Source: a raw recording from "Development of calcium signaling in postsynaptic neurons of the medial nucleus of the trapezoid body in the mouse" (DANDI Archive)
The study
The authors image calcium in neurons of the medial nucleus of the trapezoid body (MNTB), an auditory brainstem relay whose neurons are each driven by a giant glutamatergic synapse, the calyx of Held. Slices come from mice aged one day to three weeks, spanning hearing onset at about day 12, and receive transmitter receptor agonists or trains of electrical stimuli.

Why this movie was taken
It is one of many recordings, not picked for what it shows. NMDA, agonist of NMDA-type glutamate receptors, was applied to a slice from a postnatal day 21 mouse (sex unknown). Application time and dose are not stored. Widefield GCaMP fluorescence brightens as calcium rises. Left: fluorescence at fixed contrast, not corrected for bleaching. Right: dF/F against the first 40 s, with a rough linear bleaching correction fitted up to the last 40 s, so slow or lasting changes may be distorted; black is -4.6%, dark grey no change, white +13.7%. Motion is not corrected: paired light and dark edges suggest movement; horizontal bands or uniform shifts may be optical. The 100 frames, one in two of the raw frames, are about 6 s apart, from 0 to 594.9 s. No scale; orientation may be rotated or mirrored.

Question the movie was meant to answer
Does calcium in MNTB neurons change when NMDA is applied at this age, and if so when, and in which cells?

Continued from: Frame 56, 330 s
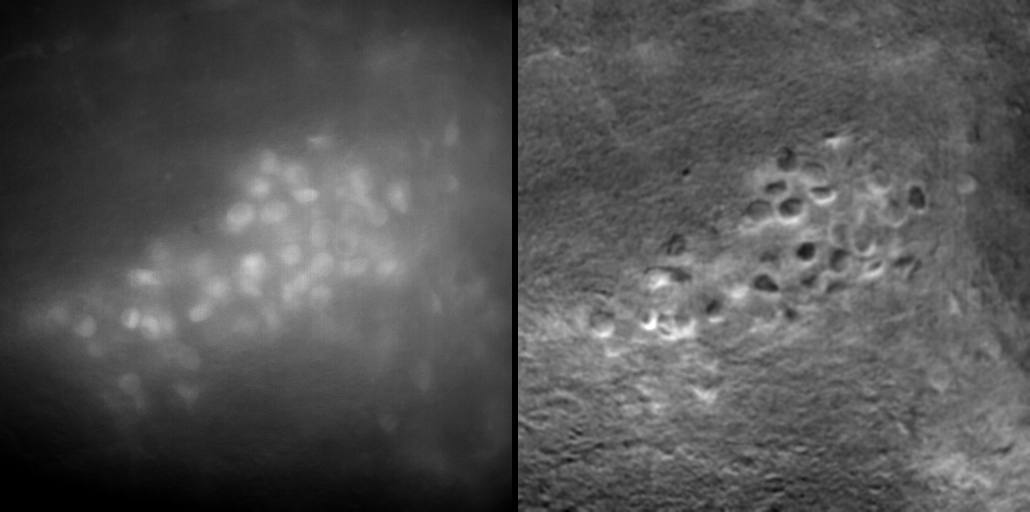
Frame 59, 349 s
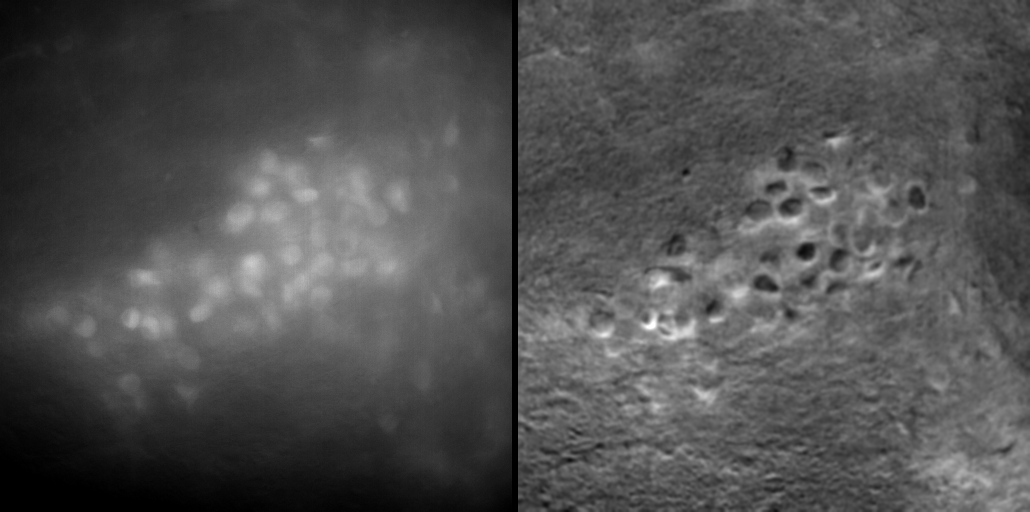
The MNTB neurons continue to clear calcium slowly over another 19 s, with no cell recruited. By eye the pattern barely changes: the small mid-cluster soma stays pale across its body, the late responder at the narrow end remains grey above its pale lower edge, and the bright-resting neurons stay dark. Yet since 312 s the late responder has lost about 1% against its surroundings and the mid-cluster soma around half a percent, while the silent neurons have lost almost nothing. A fall confined to the cells that had risen fits pumps and exchangers removing calcium as entry wanes, better than bleaching or focus drift, which should affect silent cells too. The crescents persist because the slice stays displaced, so they give no measure of retained calcium.

The tissue between and beside the neurons dims very slightly by 349 s, including cell-poor areas, while the slice edges do not. That separates it from the edge flicker, and it could be the last of the diffuse response clearing or out-of-focus light from the fading somata, though uneven bleaching remains possible.

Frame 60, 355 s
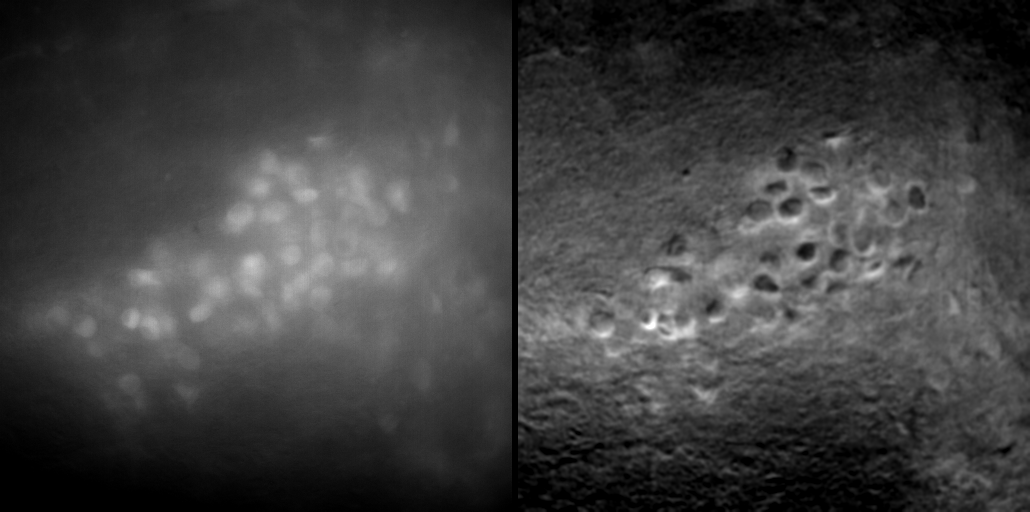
The MNTB neurons keep their uneven calcium pattern over these 6 s, with no cell recruited and none visibly recovering. The small mid-cluster soma stays pale, the late responder at the narrow end remains grey above its pale edge, and the bright-resting neurons are as dark as before. Any remaining calcium entry or clearance is therefore too slow to resolve between neighbouring samples, while the unchanged crescents still leave displacement as part of the pattern.

The tissue along two opposite slice edges darkens sharply, much as it did at 324 s, while the band containing the principal cells barely changes. Calcium leaving processes would not be expected to follow such broad bands through cell-poor tissue, so uneven light or fluid above the slice is again the likelier cause. The diffuse patch at the far corner dims with its surroundings and keeps its excess over them, so this drop is flicker rather than recovery. The slight dimming around the neurons by 349 s is a separate change: it does not deepen here, as the edges darken.

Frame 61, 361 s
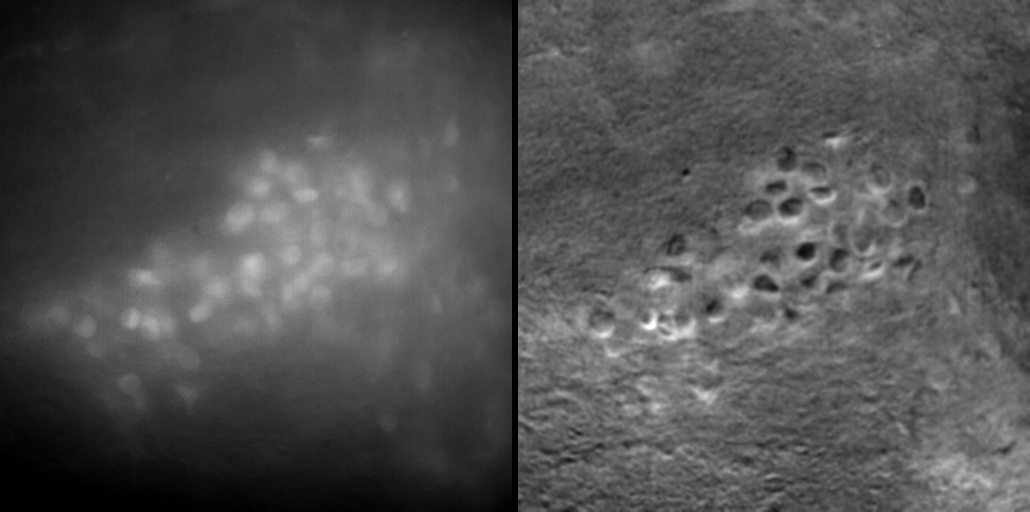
The MNTB neurons neither gain nor visibly shed calcium over these 6 s. The small mid-cluster soma stays pale, the late responder at the narrow end keeps its pale lower edge, and the bright-resting neurons remain dark. The somatic pattern has therefore outlasted two cycles of dimming and recovery in the surrounding tissue, so that flicker did not create it, although a lasting tissue shift could still account for the crescents.

The tissue along both slice edges regains the brightness it lost by 355 s, while the tissue around the principal cells changes little and, if anything, dims slightly. Opposite changes across cell-poor tissue fit a redistribution of light better than a new wave of NMDA-driven calcium entry. The diffuse patch at the far corner is again clearly paler than its neighbours. It gained that excess with the response at 162 to 186 s and has since lost about 40% of it, so a fixed optical difference does not explain it. Calcium slowly clearing from processes or deep cells fits, though slow bleaching or focus change could add to the fall.

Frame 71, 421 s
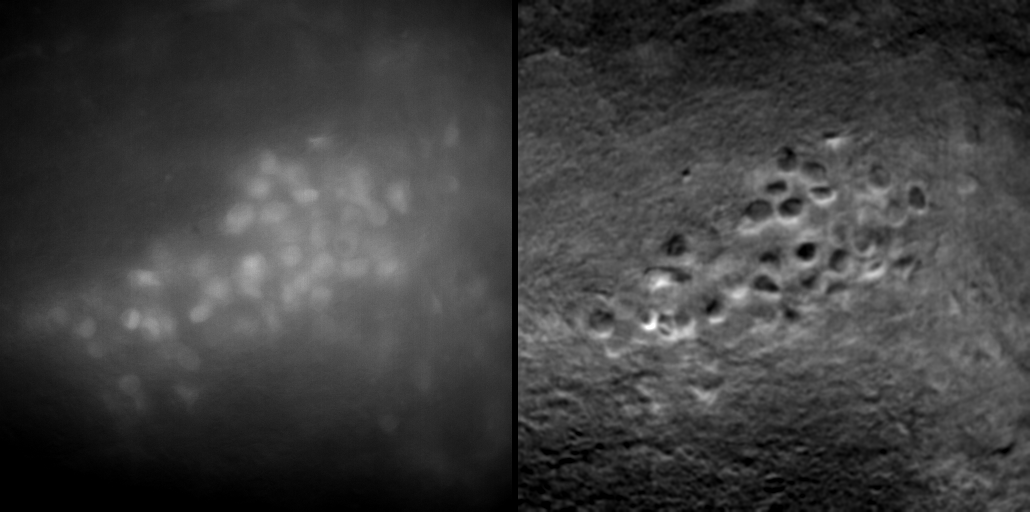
The MNTB neurons that answered now come close to their pre-response calcium over this minute, a slow decline that the 6 s steps could not resolve. With the slice's movement allowed for, the late responder at the narrow end loses its last 1 to 1.5% and its neighbour follows it back to its level before the rise. At the broad end, one rimmed cell darkens inside while its pale rim weakens. The silent neurons stay level, so the loss belongs to the cells that had risen and fits clearance of calcium as entry wanes, although poorer focus could exaggerate it. The small mid-cluster soma is still slightly pale, and one pale soma near the narrow end does not fall at all, so recovery is uneven. No new cell is recruited.

The diffuse patch at the far corner also continues its slow fade relative to its neighbours, consistent with calcium clearing from processes or deep cells, although slow lighting or bleaching changes remain alternatives. The sharp dimming at 421 s spans both slice edges regardless of cells, so it resembles the earlier flicker rather than recovery.

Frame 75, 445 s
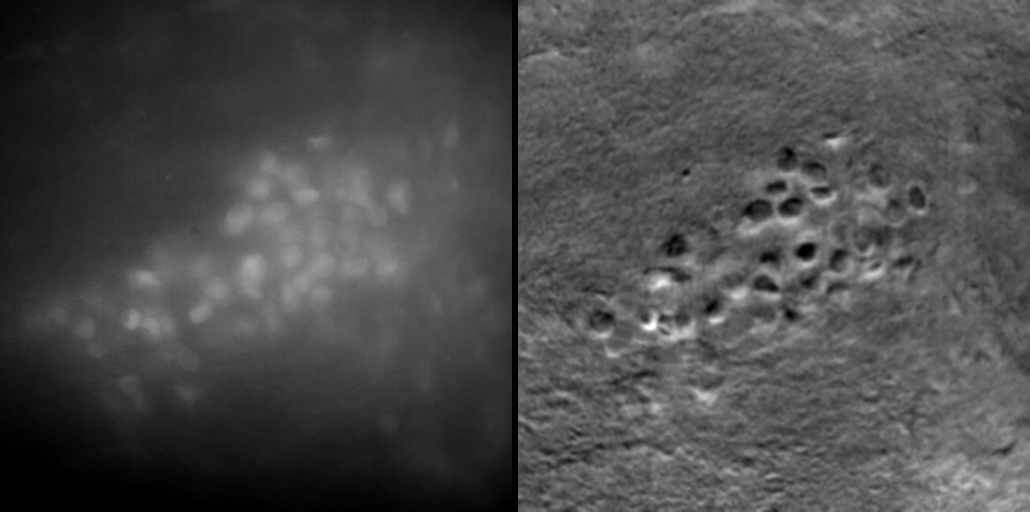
The MNTB neurons show almost no further calcium change over these 24 s, as expected once most responders are back near their earlier level. No cell is recruited. The small mid-cluster soma is perhaps slightly less pale by 445 s, the late responder at the narrow end keeps its pale lower edge, and the bright-resting neurons stay dark. With the late responder's soma as a whole no longer above its surroundings, that pale edge is better read as displacement than as retained calcium: the slice, nearly still through much of the previous two minutes, is sliding again, which sharpens the crescents without any calcium entry.

The tissue along both slice edges rebrightens by 427 s, dims again at 439 s and recovers by 445 s, while the somatic pattern hardly changes, so this is again better read as optical than as waves of calcium. The diffuse patch at the far corner is visibly pale at 427 and 445 s, when the edges are bright, but its excess over its neighbours goes on shrinking a little. Slow clearance there remains possible.

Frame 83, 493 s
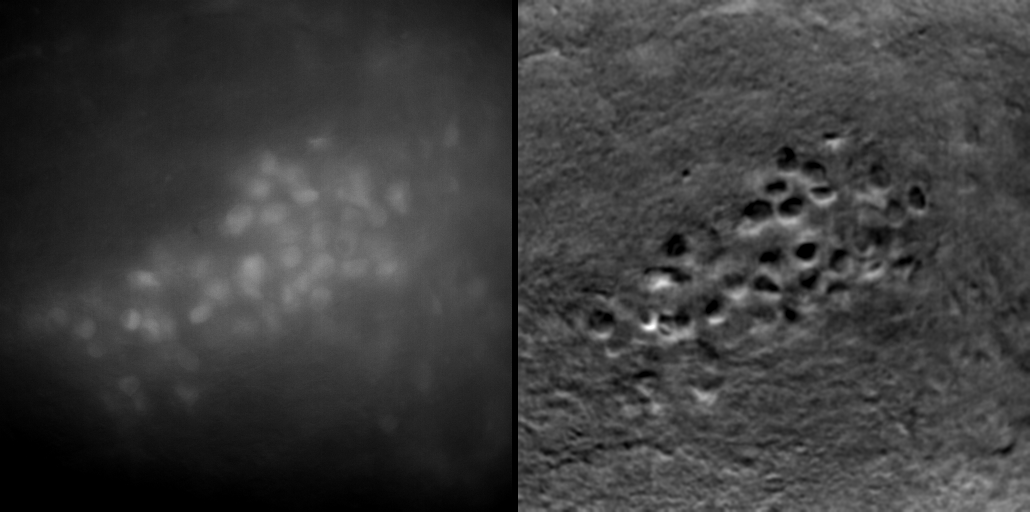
The MNTB neurons show no further calcium change of their own, while fluorescence across the whole slice declines a little faster than before. From about 463 s, tissue darkens step by step to 493 s beside the broad end, but also beyond the narrow end and below the cluster, where it falls most, in cell-poor tissue as well. Somata darken with it: responders and silent cells alike keep the same level against their surroundings. Calcium leaving NMDA-excited neurons should set responders apart, so bleaching or drifting light fits this loss better, and a bleaching correction that assumes a straight line would turn a change in fading rate into an apparent signal.

The far-corner patch is the exception, because it also fades against its neighbours and by 493 s has lost the excess it gained with the response. Calcium clearing from processes and deep, out-of-focus cells could explain that. No neuron is newly recruited. The small mid-cluster soma is only faintly above its surroundings, the late responder keeps its pale edge as the slice goes on sliding, and the bright-resting neurons stay dark.

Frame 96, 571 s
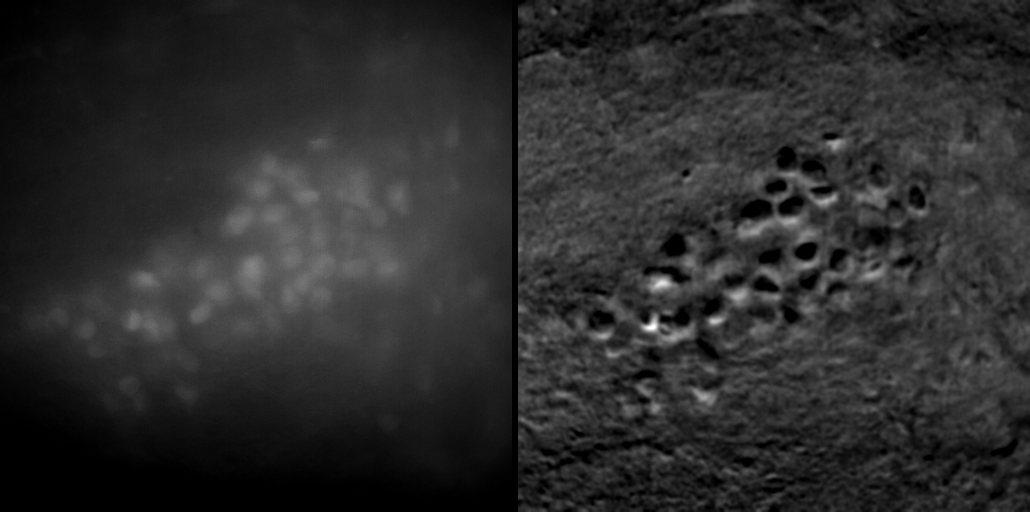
The MNTB neurons show no new calcium rise over these 78 s and little sign of further clearance. Several already dark principal cells look darker still, including pairs at the broad end and an elongated cell beside the narrow end, but most change by only about half a percent or less against their surroundings once the slice's continued slide is allowed for, and the change is not confined to cells that had responded. Displacement, softer focus and greater bleaching of indicator-rich somata therefore explain the deepening better than calcium falling below rest.

The late responder keeps its pale lower edge although its soma as a whole is at its pre-response level, so that edge is displacement. A cell outside the narrow end and one soma near that end stay pale, and whether they retain calcium is unresolved. The far-corner patch keeps fading, now below its level before the response, so at least this late part of its fall cannot be NMDA-driven calcium clearing.

The tissue beside the broad end fades no differently from the rest of the slice. Edge dimming at 505 s reverses within 6 s and returns at 535 and 571 s, again resembling optical flicker.

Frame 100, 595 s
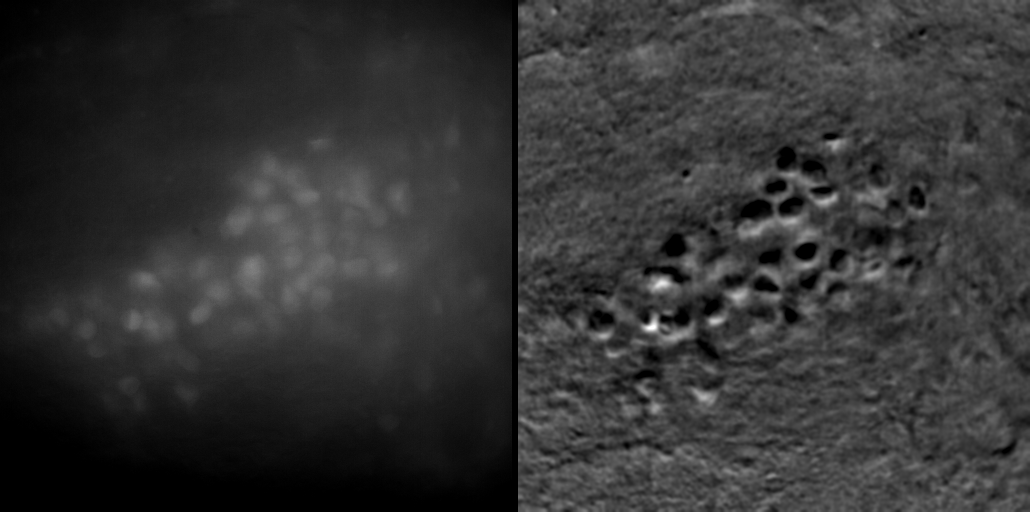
The MNTB neurons end the recording with no new calcium rise and no further resolvable recovery. From 571 to 595 s the dark principal cells stay as dark, and the late responder and the cell outside the narrow end keep their pale lower edges. The slice edges rebrighten within 6 s while these somata barely change, repeating the optical flicker. The nearly neutral surround cannot be taken as full calcium recovery, because the bleaching correction is fitted to this closing period.

Across the movie, the best evidence for an NMDA response is the whole-soma brightening that starts at 162 to 168 s, passes from cell to cell until about 290 s, and is back near its starting level by about 420 s in most responders. Roughly two thirds of the somata that can be followed take part, so many day-21 neurons probably still admit calcium after NMDA, directly or through depolarization and network input. About ten, including several of the brightest at rest, never rise against their surroundings even when movement is allowed for. That makes a large response in them unlikely, but bleaching and lost focus could have masked a small one, and it does not prove that they lack receptors.

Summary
MNTB principal neurons relay input from the calyx of Held. Their NMDA receptors can admit calcium. In other work they are reduced around hearing onset [PMC6961283], but a faster NMDA current, with GluN2C the dominant subunit message, persists in mature MNTB [PMC4929335]. Here the GCaMP-expressing neurons stayed quiet at first; a step loss of light at 48 s and gradual somatic darkening to 132 s reflected optics, drift or bleaching more than calcium loss. From 162 s a branching process and diffuse patches outside the cluster brightened, and at least three principal cells rose in the same sample. More somata followed to 180 s, a delayed cell by 192 s, narrow-end cells at 216 to 258 s, and the last peaks came at 264 to 288 s, while earlier responders were already falling. Single-cell rises were about 1 to 5% above their surroundings. Probably NMDA admitted calcium directly, through depolarization, or through excited partners. Most responders then declined slowly and were near their starting level by about 420 s, consistent with waning entry and clearance by pumps and exchangers. The slice slid steadily from about 180 s and lost focus, which drew the persistent crescents; the repeated edge dimming was probably optical.

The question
Yes, for many cells, with the cause inferred. Calcium rises in about two thirds of the MNTB somata that can be followed (21 of 31), beginning between 156 and 168 s, with onsets and peaks spread to about 288 s. The best evidence is whole-soma brightening at 162 to 180 s, 192 to 204 s and 246 to 258 s. Frame 168 s shows the start, 258 s the narrow-end peak, and 318 s crescents that should not be read as calcium. About ten somata, several of them bright at rest, never rose against their surroundings. Two day-14 recordings and one day-7 recording under NMDA begin to rise at about 150 to 170 s, which supports drug arrival as the trigger; two other day-21 recordings show no comparable shared rise, so this slice's response may not be typical of its age. Without the application time, a wash control or a blocker, the movie cannot prove that NMDA caused the rise, give its latency, or separate direct from relayed entry.

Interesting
First, the earliest principal cells and the structures outside the cluster rose within the same 6 s sample. This leaves direct opening of the neurons' own NMDA receptors as plausible as relay. I am fairly sure of the near-simultaneity, but not of the outside cell types. Faster imaging of cell-type-specific GCaMP, with tetrodotoxin and AMPA and glycine receptor blockers, would test relay.

Second, neurons responded on individual schedules over two minutes. The narrow-end tip peaked about 90 s after the first somata, yet other cells near that end began by 168 s, and some broad-end and mid-cluster cells rose late or twice. A simple wave of drug along the nucleus therefore does not explain it; receptor number, magnesium relief or local excitability may differ from cell to cell. I am fairly sure of the timing, but not of its cause. A co-applied dye would track delivery, and local NMDA puffs would test single cells.

Third, several bright-resting neurons stayed dark beside responders, although two of the brightest were among the first to respond. The silent ones may have fewer NMDA receptors, high resting calcium or damage. Confidence is moderate that they lacked a large rise and low on why. A calcium-insensitive reference dye, followed by NMDA in low magnesium and patch recording, would separate these.

